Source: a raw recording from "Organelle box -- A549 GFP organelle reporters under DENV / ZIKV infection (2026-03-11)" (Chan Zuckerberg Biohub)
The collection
Live A549 human lung adenocarcinoma cells, each well carrying one GFP-tagged organelle marker, are filmed in 3D every 6 h on a spinning-disk confocal in two uninfected wells, a dengue-virus well and a Zika-virus well. It is a general survey of organelles during infection; nobody chose this field for what it shows, and it may be uneventful.

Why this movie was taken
It is one of 9 PNPLA2 fields from the dengue well (C3); Zika (D3) and uninfected (A3, B3) fields share its marker, layout and contrast. Left: GFP-tagged PNPLA2, a marker for lipid droplets, as a maximum projection that may not span the whole cell depth, gamma 0.7, brightest parts possibly saturated. Right: label-free phase, one plane, so the panels need not match in depth. 0.353 µm per pixel. Four frames, at 0, 6, 12 and 18 h after the first; filming began a few hours after virus was added (exact delay and dose not given). No channel reports which cells are infected. No correction for bleaching, drift or focus; cells can move, divide or detach unseen between frames. Fields of one well may overlap and are not independent replicates.

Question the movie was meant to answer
Do the GFP-PNPLA2 signal, its distribution, or the cells' shape and number change over 18 h in the dengue well, and if so, how and in which cells?

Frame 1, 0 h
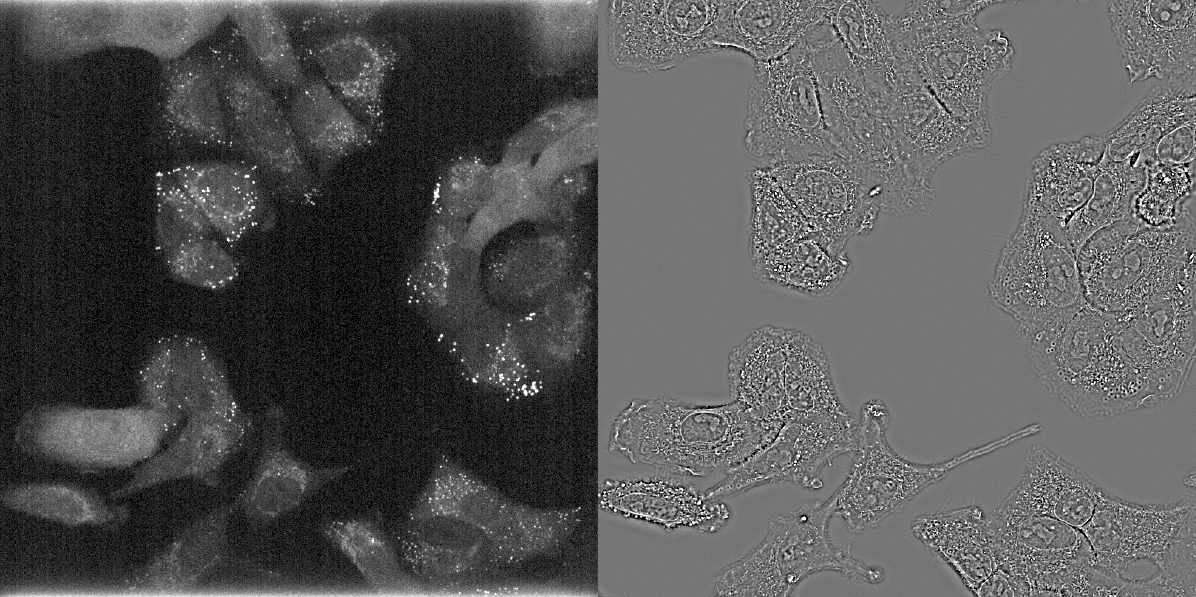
These A549 cells are starting the film with PNPLA2 split between lipid droplets and a diffuse pool, in proportions that differ from cell to cell. PNPLA2 (ATGL) is the lipase that makes the first cut in stored triglyceride; in other cells it reaches droplets from the ER, and partners such as CGI-58 and G0S2 set its activity. The tag therefore reports where the enzyme sits, not how fast it works. Dengue is known to exploit this store: its capsid binds droplets, and in other cell lines infection drives lipophagy, feeding fatty acids to β-oxidation. The film asks whether droplet-bound PNPLA2 changes over 18 h.

Many cells carry discrete puncta, probably lipase-coated droplets, often toward their free edges, as in the small upper-left group and the large right-hand island. The bright elongated cell at lower left has an almost smooth signal, so it may have few droplets or express more than they can bind; a neighbour's faint nuclear rim fits an ER pool.

Most cells are spread in islands with intact nuclei and nucleoli, one extends a long process, and a compact, high-contrast cell sits in the right-hand island. Nothing identifies infected cells, so these differences are the baseline.

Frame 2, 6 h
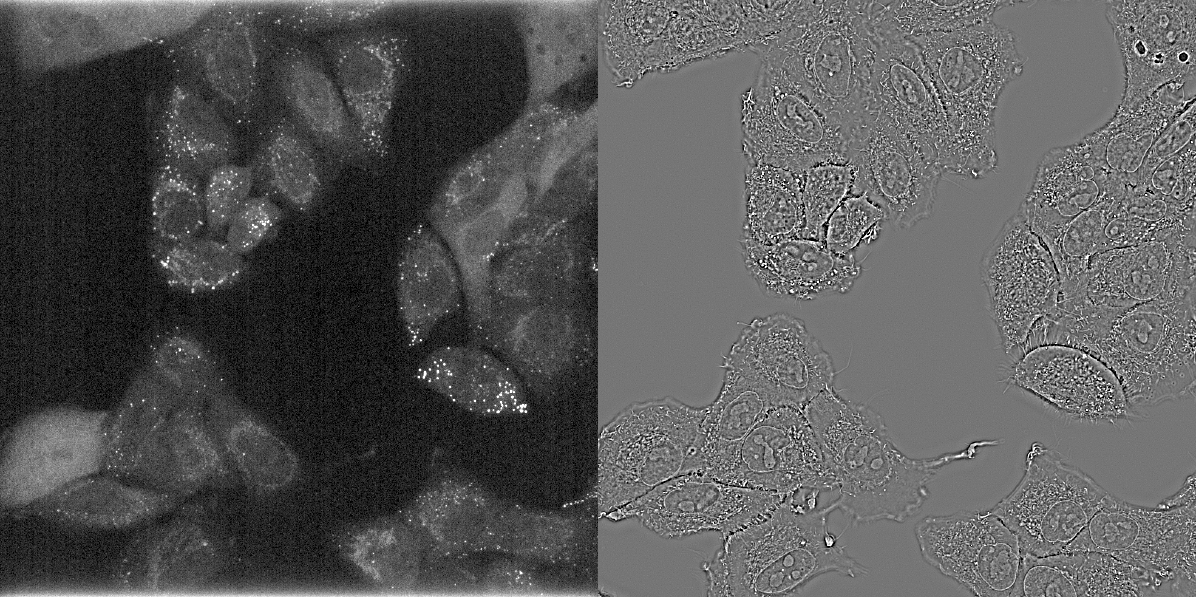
The cells keep moving and probably dividing, while most keep their droplet-bound PNPLA2. In the upper-left group, two small adjoining cells now sit among the original ones, both carrying puncta. They are probably new daughters that shared the parent's droplets, though the division fell between frames.

In the lower-left island, which has closed up as the long-process cell drew partly in, puncta are almost as numerous as at 0 h but the brightest have dimmed. Early droplet consumption or lipase release could do this, but so could cell flattening or a focus shift. The bright smooth cell still has almost no puncta, so its diffuse pool is a lasting trait.

Along the right island's free margin, two neighbouring cells have thickened. The lower has contracted into a lens ringed by retraction fibres yet keeps its bright puncta; the upper is domed and has fewer. Both may be rounding for mitosis or losing adhesion. The compact granular cell of 0 h is no longer recognisable, so it has respread or left. An upper-right cell has round, phase-dark inclusions that exclude PNPLA2, probably fluid vacuoles, since droplets would look bright. Without an infection marker, none of this can be assigned to dengue.

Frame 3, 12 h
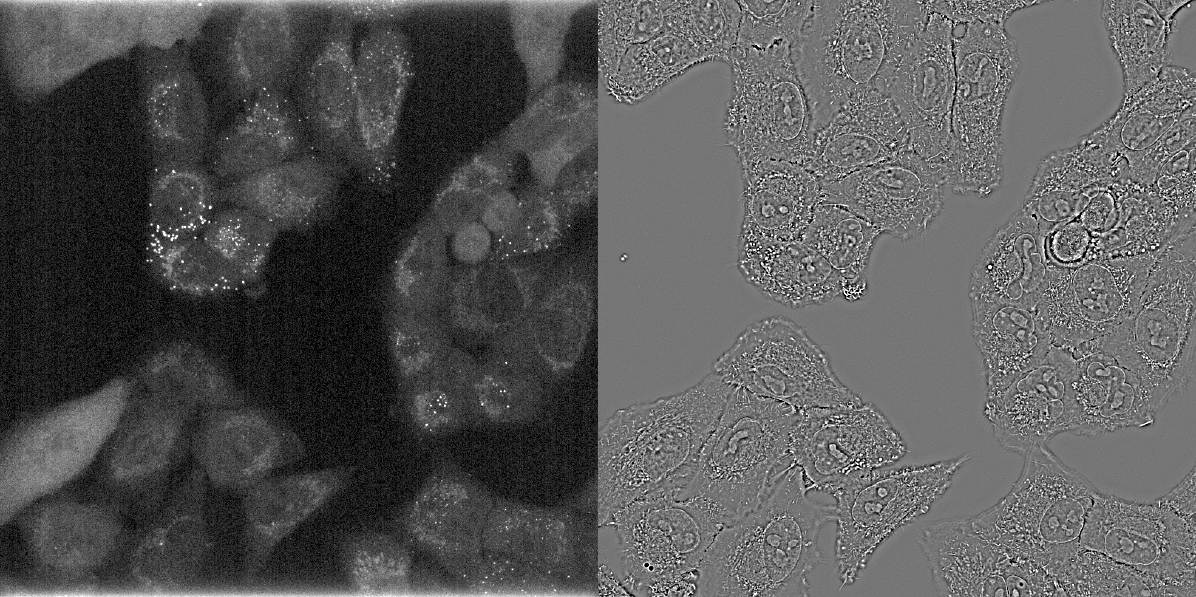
The right-hand island is gaining cells, and along its free margin nuclei now bend around a granular juxtanuclear mass where PNPLA2 has gathered. The two contracted marginal cells have been replaced by four flat ones, each with a smaller punctate cluster, which favours mitotic rounding over lost adhesion, though both divisions fell between frames. Several of their nuclei are lobed or horseshoe-shaped, with the PNPLA2 cluster lying in or beside the hollow.

In other cells dengue and Zika condense ER into a perinuclear replication compartment, and Zika's typically dents the nucleus into a bean shape (PMC10754076, PMC8699624). These cells may be infected, but recent division or a crowded Golgi-centrosome region could also shape nuclei, and an occasional uninfected cell shows a similar lobed nucleus.

Deeper in the island, two touching round, smooth cells are probably newly divided daughters of a diffuse-PNPLA2 cell, though rounding before death is possible.

Bright puncta have fallen by over a third across the field. They have nearly vanished from the lower-left island, while the upper-left group keeps as many as before, some bordering a shared junction. Droplet-bound lipase is therefore declining in most areas but not all.

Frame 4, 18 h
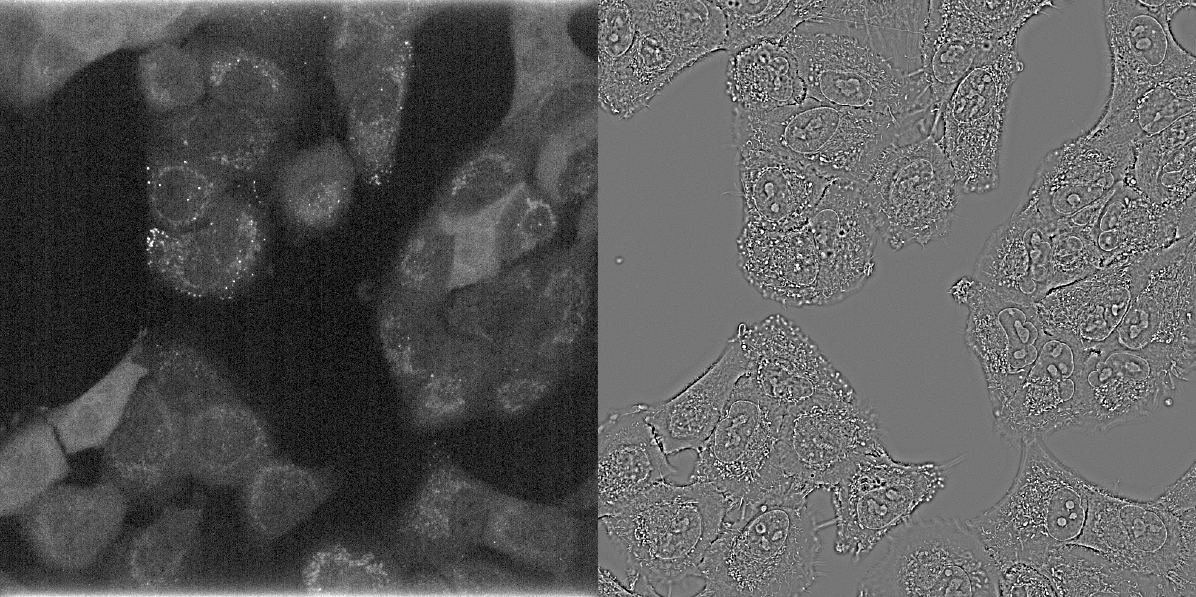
Droplet-bound PNPLA2 keeps falling across the field, now in the upper-left group too, and the lobed nuclei of the right island persist. At its lower margin several nuclei still curve around granular masses, over which bright puncta have given way to dim patches; deeper in, one such mass is rimmed by PNPLA2. Lobing that lasts six hours is less likely to be a brief after-effect of division, and it fits a viral replication compartment, though no marker confirms one.

Bright puncta are about half as many as at 12 h. Lipolysis, lipophagy or lipase release could explain this. The smooth cells dim only modestly, too little for bleaching alone, and the remaining puncta are still sharp, so simple defocus is unlikely; droplets could still lie outside the projected depth. A bottom-edge cell has dense perinuclear signal, but it looks like a reticulum more than droplets.

Division probably passes the diffuse pattern on: the bright smooth lower-left cell has been replaced by two adjoining cells, slightly dimmer and almost free of puncta. In the right island, a flat, angular, smooth cell lies where the two round ones were, which favours respreading over death, although the second daughter is not clearly traceable. The islands show no obvious loss of cells.

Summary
PNPLA2 (ATGL) starts the breakdown of stored triglyceride, and its GFP tag shows how the enzyme divides between lipid droplets and a diffuse pool, not how active it is. At 0 h, neighbouring A549 cells already differed: many carried bright puncta, often near free edges, while a few had smooth signal. Puncta changed little in number by 6 h, then fell: bright puncta in the field went from about 450 to 390, 250 and 130. The lower-left island lost nearly all of its bright ones between 6 and 12 h, while the upper-left group held out until 12 h and weakened by 18 h. Two marginal cells of the right island contracted at 6 h and were replaced by four flat cells at 12 h, probably their daughters. Several of these had lobed nuclei curved around a granular mass with PNPLA2 gathered there, an arrangement still present at 18 h. The bright smooth lower-left cell kept its pattern and was replaced by two similar cells at 18 h. The islands stayed spread and showed no obvious cell loss.

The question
Yes for the signal: bright PNPLA2 puncta fall by about 70% over 18 h, in every part of the field though at different times. Smooth cells dim by only about a quarter at most and surviving puncta stay sharp, so bleaching or simple defocus is unlikely to explain it all; projection depth remains a doubt. Four uninfected fields are mixed: three end within about 15% of their starting count, but one loses about half. A second dengue field loses about 40%. The loss here is the largest of the six, which suggests an infection effect but does not establish one. Cell shape changes too: nuclei in the right island become lobed around juxtanuclear masses. In other cells dengue and Zika gather ER beside the nucleus, and Zika's compartment bends it (PMC10754076, PMC8699624). An occasional uninfected cell also has a lobed nucleus, and no infection marker is present, so infection of these cells is probable at best.

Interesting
1. Lobed nuclei hug granular, PNPLA2-gathering masses (12–18 h, right island). The shape is clear and lasts 6 h; its viral origin is a guess. In astrocytoma cells mature dengue compartments appeared only at 48 h (PMC8699624), so these would be early. Staining for dsRNA, NS3, ER and Golgi would decide.

2. In the same cells PNPLA2 shifts from bright edge puncta (0 h) to smaller juxtanuclear clusters (12 h) and dim patches (18 h). Droplets may be carried inward or consumed, or division may reset their position. Confidence is moderate, because the cells were not followed continuously. A neutral-lipid dye, lysosome marker and full-depth imaging, with and without nocodazole or a PNPLA2 inhibitor active on the human enzyme, could separate these.

3. Smooth PNPLA2 appears heritable (0–18 h, lower left). Daughters may inherit high expression, few droplets or weak droplet targeting. The persistence is fairly certain, the lineage less so. Frequent imaging with a lipid dye, then oleate loading, would show whether these cells lack droplets or fail to recruit the lipase.

4. An upper-right cell contains round, phase-dark inclusions that exclude PNPLA2 at 6 h, not evident there at 0 or 12 h. They are probably transient fluid vacuoles or macropinosomes; dextran uptake and LAMP1 labelling would test this.

